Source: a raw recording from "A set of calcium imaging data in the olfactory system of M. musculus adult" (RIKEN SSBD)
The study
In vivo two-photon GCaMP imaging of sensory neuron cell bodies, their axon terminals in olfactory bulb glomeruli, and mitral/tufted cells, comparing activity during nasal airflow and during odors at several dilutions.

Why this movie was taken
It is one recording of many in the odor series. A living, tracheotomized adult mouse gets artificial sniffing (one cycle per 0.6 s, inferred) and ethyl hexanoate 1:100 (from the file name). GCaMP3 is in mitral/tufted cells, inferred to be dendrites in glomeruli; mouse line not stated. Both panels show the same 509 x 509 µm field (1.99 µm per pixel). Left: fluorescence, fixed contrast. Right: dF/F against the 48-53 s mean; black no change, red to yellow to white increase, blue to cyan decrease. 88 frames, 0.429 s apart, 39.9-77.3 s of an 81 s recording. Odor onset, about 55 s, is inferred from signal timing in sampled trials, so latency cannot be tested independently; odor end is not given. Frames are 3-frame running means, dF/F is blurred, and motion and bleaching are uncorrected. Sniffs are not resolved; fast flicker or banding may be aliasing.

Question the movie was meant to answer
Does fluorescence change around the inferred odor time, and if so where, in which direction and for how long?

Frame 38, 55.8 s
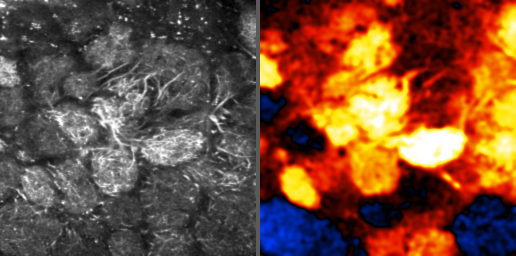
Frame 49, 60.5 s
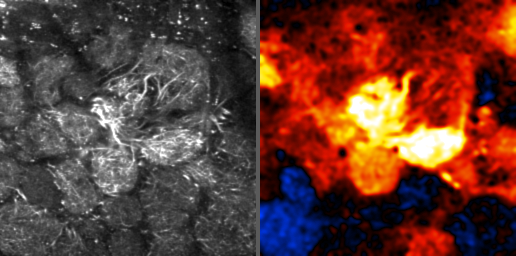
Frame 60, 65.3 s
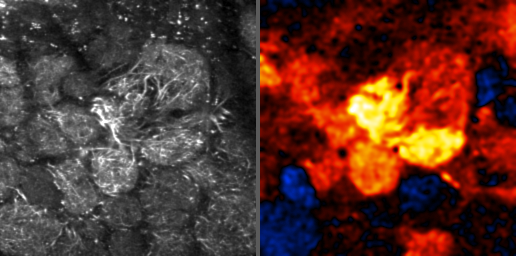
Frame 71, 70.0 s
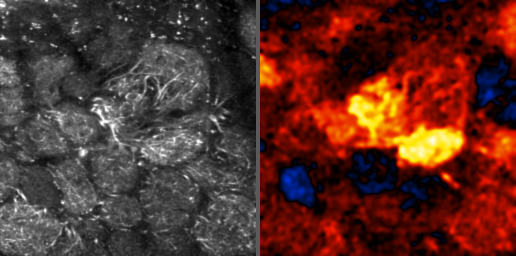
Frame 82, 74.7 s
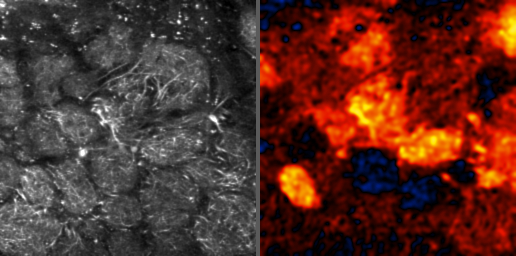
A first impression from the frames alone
The glomerulus that shuts off first also comes back first, which a simple sensitivity-ordered block does not predict. Seen: the oval loses its rise by 57.5 s and turns positive again by 71.7 s. The upper glomerulus fades later, after 57.5 s and over several seconds, and stands out again only by 73.9-74.7 s. Established: if depolarization block depends only on momentary concentration, the most sensitive axons should block first and recover last as odor thins. Inference: the order here is first out, first back. That fits glomerulus-specific speeds of adaptation, recovery or inhibition better than a pure concentration threshold. The upper glomerulus may have declined for a different reason, and only two glomeruli are compared clearly.

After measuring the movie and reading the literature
First off, first back is no general rule
In one patch of a mouse's smell center, one small glomerulus was first to switch off and, among the four areas that fell about to baseline, first to come back in 3 of 3 trials, but three areas that only partly faded returned before it, so there is no general order and the cause is untested.

The test that would decide this claim, each glomerulus's sensitivity set against its off and return times with odor measured at the nose, cannot be run: no dilutions, odor trace or sensory-neuron movies were available. The general version of the claim came out against it in the data.

What is seen. Calcium here is inferred to be in mitral/tufted dendrites. In 3 of 3 trials the small oval fires briefly, falls below baseline around 57.5-58 s, stays there until about 70 s and returns strongly. The upper glomerulus reaches half-off 1.8-1.9 s later and half-return 0.6-1.6 s later, robust to moving the regions. Among the four areas that fall to about baseline, the oval is first off and first back in 3 of 3 trials.

What counts against it. Three further areas fade partly, later than the oval, and return before it, so among six areas the oval is first off but fourth back in 3 of 3 trials. First-off-first-back order holds in only 6, 5 and 7 of 15 pairs, and in 3, 4 and 3 of 6 pairs among the fully silenced areas: no rule. Nor is the start of return securely ordered. The first 10% of rise ties in one trial, and reverses there with background subtracted; by a 4-SD criterion the upper starts first in two of three trials. The later half-return of the upper partly reflects its shallow second rise, 21-22% of its first peak.

Could processing produce it? A 3-frame mean cannot create a 1.8 s off-gap or a large second rise, but it blurs gaps under about 1.3 s, including most of the oval-upper return gap in a single trial. Sampling is 0.43 s and raster direction is assumed; ranks survive either direction. Drift, bleaching and bleed-through do not explain the oval.

What is untested. Three glomeruli switch at 67.3-68.0 s, which I infer is odor end; the oval returns about 3 s later. Re-emergence as odor clears, with channel-specific kinetics, is my leading inference (40%), but the oval itself breaks a strict sensitivity order. Separate recovery speeds (30%) and offset rebound (20%) remain. Receptor-neuron block, adaptation and bulb inhibition cannot be told apart.

The nearest paper I opened, PMC11908152, shows reduced responses of sensitive mitral/tufted glomeruli at high concentration; silencing and post-odor activity are also published. PMC6666444 could not be opened, and the source paper was not found. What is left as new is a within-trial off/return comparison in six areas of one field: modest.

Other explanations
1. Glomerulus-specific speeds of adaptation, recovery or inhibition without concentration thresholds (first reader's view), about 30%. For: oval versus upper, and oval versus y108; off and return times are not strictly ordered either way. Against: only 5-7 of 15 pairs are first-off-first-back; recovery of the oval and upper waits for the inferred odor end. Untested.
2. Odor-offset or network rebound, about 20%. For: three glomeruli switch at 67.3-68.0 s; top right dips and turns up at 68.7 s, just after; post-odor M/T activity is published. Against: the oval starts about 3 s later and was also excited at onset.
3. Artefact, about 5% for the on-off-on pattern and the half-time order. It is large, repeated, and survives ROI shifts; oval survives ring subtraction. For the START order and the oval-y108 off order, artefact or insufficient time resolution is quite possible.
About 5% is left for causes not listed, such as a change in airflow or sniffing at odor end.

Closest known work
Nearest opened: PMC11908152. Same: mouse M/T glomeruli, with more sensitive ones reduced at high concentration, attributed to bulb inhibition. Differs: compares amplitudes across concentrations and states the decrease is not rapid adaptation; no within-trial return order in the passages read.
PMC13066794 (opened). Same: M/T glomerular activity lasting seconds after odor. Differs: ON and OFF ensembles are inverted; no off/return order in the parts read.
PMC7198493 (opened). Same: burst, silence, delayed recovery in mouse receptor neurons. Differs: mainly OMP mutants, receptor-neuron recordings.
PMC8474650 (opened): M/T adaptation varies between glomeruli; repeated pulses.
PMC4585128 (opened): peripheral habituation after 30 s odor; tests later pulses.
PMC9925048 (opened): locust receptor-neuron motifs including offset.
PMC6666444 (Lecoq 2009, Peripheral adaptation codes for high odor concentration in glomeruli): not open, known by title only; possibly the closest.
Left as new: the off-time and return-time comparison within a trial, in 6 areas of one field. Not found in passages read; only parts of each paper were read.

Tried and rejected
Onset as a sensitivity proxy: after raster correction the oval leads the upper by about 0.35-0.5 s, under one sniff and within the running-mean window; no ranking claimed.
Break points: oval and upper differ by 0/0.3/0.9 s; fits were unstable for the upper and right-edge areas.
Ring subtraction: oval unchanged; upper sub-regions lose much of their return (amplitude falls to about 0.15-0.33) because responding neighbours are subtracted, so part of the upper's return may be shared with surrounding neuropil.
Upper's top edge begins its return at 70.1-70.7 s, as early as or before the oval at 70.7-70.9 s (no raster correction).
Background offset of 3 units was usable; the 5-unit run stopped with an error.
Averaging: gaps under about 1.3 s (3-frame window) are not trusted singly. Raster direction was assumed; ranks hold for downward, upward and none.
Positive control: the same kind of half-time measure finds lower-central switching off at 67.7-67.8 s in 3 of 3 trials.

